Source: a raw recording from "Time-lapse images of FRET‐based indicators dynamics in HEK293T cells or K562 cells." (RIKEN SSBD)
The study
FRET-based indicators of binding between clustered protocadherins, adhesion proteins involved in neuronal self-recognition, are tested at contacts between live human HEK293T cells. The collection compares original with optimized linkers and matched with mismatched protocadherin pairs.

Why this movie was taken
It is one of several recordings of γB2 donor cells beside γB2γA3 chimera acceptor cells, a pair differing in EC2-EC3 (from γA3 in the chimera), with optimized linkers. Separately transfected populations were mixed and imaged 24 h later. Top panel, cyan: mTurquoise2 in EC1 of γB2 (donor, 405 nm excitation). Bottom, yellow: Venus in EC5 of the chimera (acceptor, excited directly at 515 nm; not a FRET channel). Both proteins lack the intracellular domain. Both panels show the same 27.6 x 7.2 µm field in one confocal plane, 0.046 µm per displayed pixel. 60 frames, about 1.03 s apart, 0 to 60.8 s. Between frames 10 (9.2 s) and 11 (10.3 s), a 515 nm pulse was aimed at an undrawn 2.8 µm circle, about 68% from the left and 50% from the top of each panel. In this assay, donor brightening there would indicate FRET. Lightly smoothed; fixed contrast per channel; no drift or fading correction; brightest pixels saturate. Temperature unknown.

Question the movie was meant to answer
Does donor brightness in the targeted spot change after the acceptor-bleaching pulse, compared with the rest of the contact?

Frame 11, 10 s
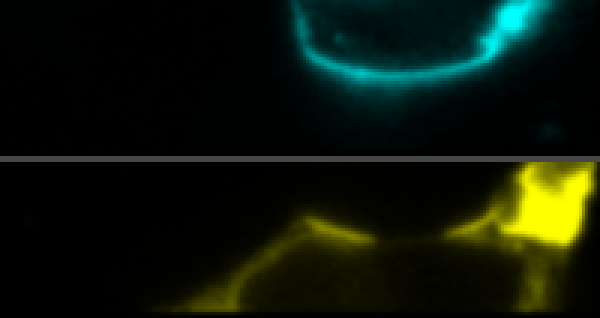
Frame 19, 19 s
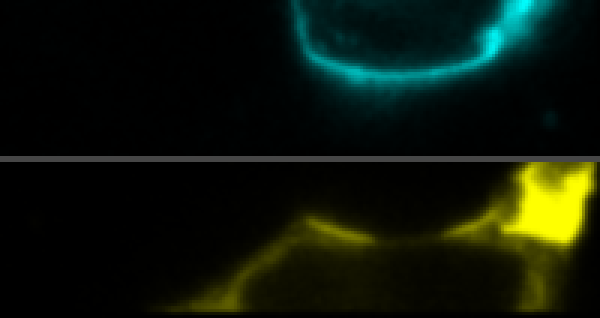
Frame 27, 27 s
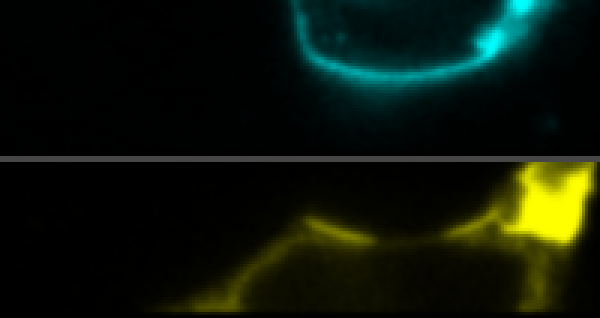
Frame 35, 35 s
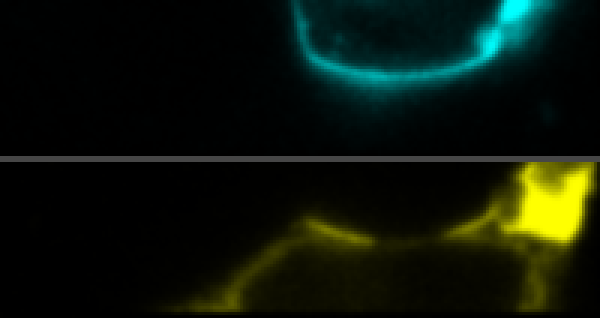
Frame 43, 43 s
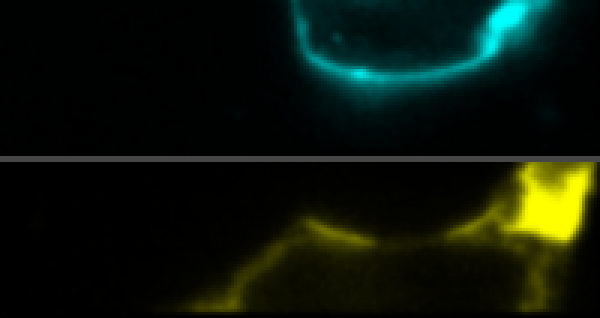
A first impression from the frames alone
A tail-less, mismatched chimera stays almost immobile at the contact without detectable FRET. The frames show a Venus gap of about 3.5 µm that keeps its width and sharp ends for about 50 s, with only a faint line across it. The earlier notes estimated an end shift below 0.1 µm and early recovery from about 13% to 18%. A freely diffusing membrane protein would blur such ends in seconds. The construct lacks its intracellular domain and its EC2-EC3 should not match γB2, so neither direct tail anchoring nor strong trans-binding readily explains this. My inference is that cis-assembly, crowding in the cleft or a trans-contact in a FRET-poor geometry holds it.

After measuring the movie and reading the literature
Tail-less protocadherin barely moves at cell contacts
At contacts between living cells, most of a protocadherin without its inner tail stayed in place for 50 seconds in all six movies examined, five with partners that gave no clear binding signal and one with a matching partner.

What these data cannot settle comes first: no movie bleaches a clear free membrane, an unrelated membrane protein or a cis mutant, so why the protein stays put is untested. That it stays put is well supported.

In the main movie the bleached gap is 3.59 µm wide (sd 0.06) for 50 s and its ends shift by 0.03-0.05 µm. Adding artificial diffusion to the same profile and refitting places the bulk at or below about 0.0005 µm²/s. The gap persists in all six movies opened, five mismatched and one matched. Five of six give an apparent diffusion of 0.0005 µm²/s or less; movie 05 is the exception at 0.0036, its edge broadening from 0.52 to 0.74 µm. The brightness pattern along unbleached contact also persists in six of six (correlation 0.81-0.99 after about 45 s). 

FRET is 34% in the matched movie and 0.9-4.2% in the five mismatched ones, although the reciprocal movie's donor ratio rises 5.6%, more than its pre-bleach scatter. So the matched level of trans-FRET is not needed for immobility, and immobility is not peculiar to the mismatch. One measurement leans the other way: the small recovered fraction is 0.055-0.134 in four mismatched contacts with chimera acceptor, 0.033 in the reciprocal and 0.016 in the matched contact. Trans-binding may add some restraint; one matched movie cannot show it, and the fading correction inflates these values.

Could processing create this? The gap is visible in single frames, with no duplicated frames. The movies are lightly smoothed and single-plane, so edges are blurred slightly and out-of-plane membrane is unseen, but smoothing cannot keep an edge sharp over time. The even early rise of about 5% may be reversible Venus dark states, a small fast pool or out-of-focus light. 

Same-cell assembly plus cleft crowding is my preferred cause, inferred. The tag is monomeric and the tail deleted; γB2 trans-binding is strictly homophilic in solution; tail-less γB4 forms ordered arrays at HEK293 contacts, though including trans dimers. Against it, homophilic cis binding is relatively weak. Generic membrane slowness is the main rival: interior haze hardly recovers either. A FRET-poor trans contact is not excluded; twofold contact enrichment in main favours it, its absence in movie 05 does not.

The nearest paper is the source, PMC8593154: it reports the missing FRET (Fig 3d) and, by its caption, Venus over time for matched contacts (Fig 2d), but no mobility analysis. Tail-less E-cadherin behaves oppositely. What is left as new is the comparison of mobility at mismatched and matched contacts, within an open-access search.

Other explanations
1. Generic slowness of this membrane, geometry or temperature (about 27%). For: no unrelated-protein control; interior haze also barely fills (0.61 to 0.64-0.69 main; 0.33 to 0.40 reciprocal), though haze may be out-of-focus contact light. Against: transferrin receptor FRAP in HEK293T was fitted for recovery within 60 s, different protein and geometry. Dead or fixed cells are unlikely: a donor spot travels along the contact at 38-46 s (supplied frames). 
2. Trans contact in a FRET-poor geometry or of low affinity (about 17%). For: acceptor 2.1-2.3 times brighter at the contact than on the flank in main (matched 2.7-2.8); small donor-ratio rise in the reciprocal movie. Against: _05 contact/left flank is only 1.0-1.1 and tilt confounds; γB2 EC1-4 showed no heterophilic binding, KD limit about 200 µM; the chimera segregates from γB2 cells. 
3. Capture by endogenous proteins of the partner cell (about 8%); untested. 
4. Measurement artefact (about 3%): the bleach gap is a raw-frame feature, and injected diffusion of 0.001 µm²/s would widen both main edges beyond what was measured.

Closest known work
Nearest: PMC8593154 (opened), the source: same constructs and bleaches, mismatched pair lacks FRET; mobility not analysed. New here: the gap persistence and diffusion bound, mismatched beside matched. 
PMC11830823 (opened in passages): tail-less γB4 forms an ordered zigzag at HEK293 contacts; matched isoform, electron microscopy, no FRAP found. 
PMC4728362 (opened in passages): FRAP of E-cadherin at junctions; loss of tail, cis or trans each lowers the immobile fraction to that of a non-functional mutant; opposite outcome, different protein and cells. 
PMC8901172 (opened in passages): strictly homophilic trans, promiscuous cis; solution biophysics. 
PMC6026700 (opened in passages): HEK293T FRAP of transferrin receptor and GPI probe. 
PMC3847041, PMC4660814, PMC10544333 (opened, no FRAP match).

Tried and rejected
Slow inward diffusion as the source of the partial refill: rejected, the early increment is uniform. Late refill in main as real exchange: mostly a fading-correction effect, raw gap flat. Mismatch-specific immobility: rejected, the matched contact is at least as still. My earlier statement that matched and mismatched are equally still was too strong: recovered fractions differ in the direction of stiller matched, with n=1. My earlier limit of 0.0003 µm²/s was tied to the start frame and is loosened to 0.0005. Interior haze as a mobile control: inconclusive. Reciprocal contact tip as a free-membrane bleach: inconclusive. Contact enrichment as proof of trans-binding: rejected, inconsistent. The second matched and the chimera-chimera movies were not opened (limit of five).

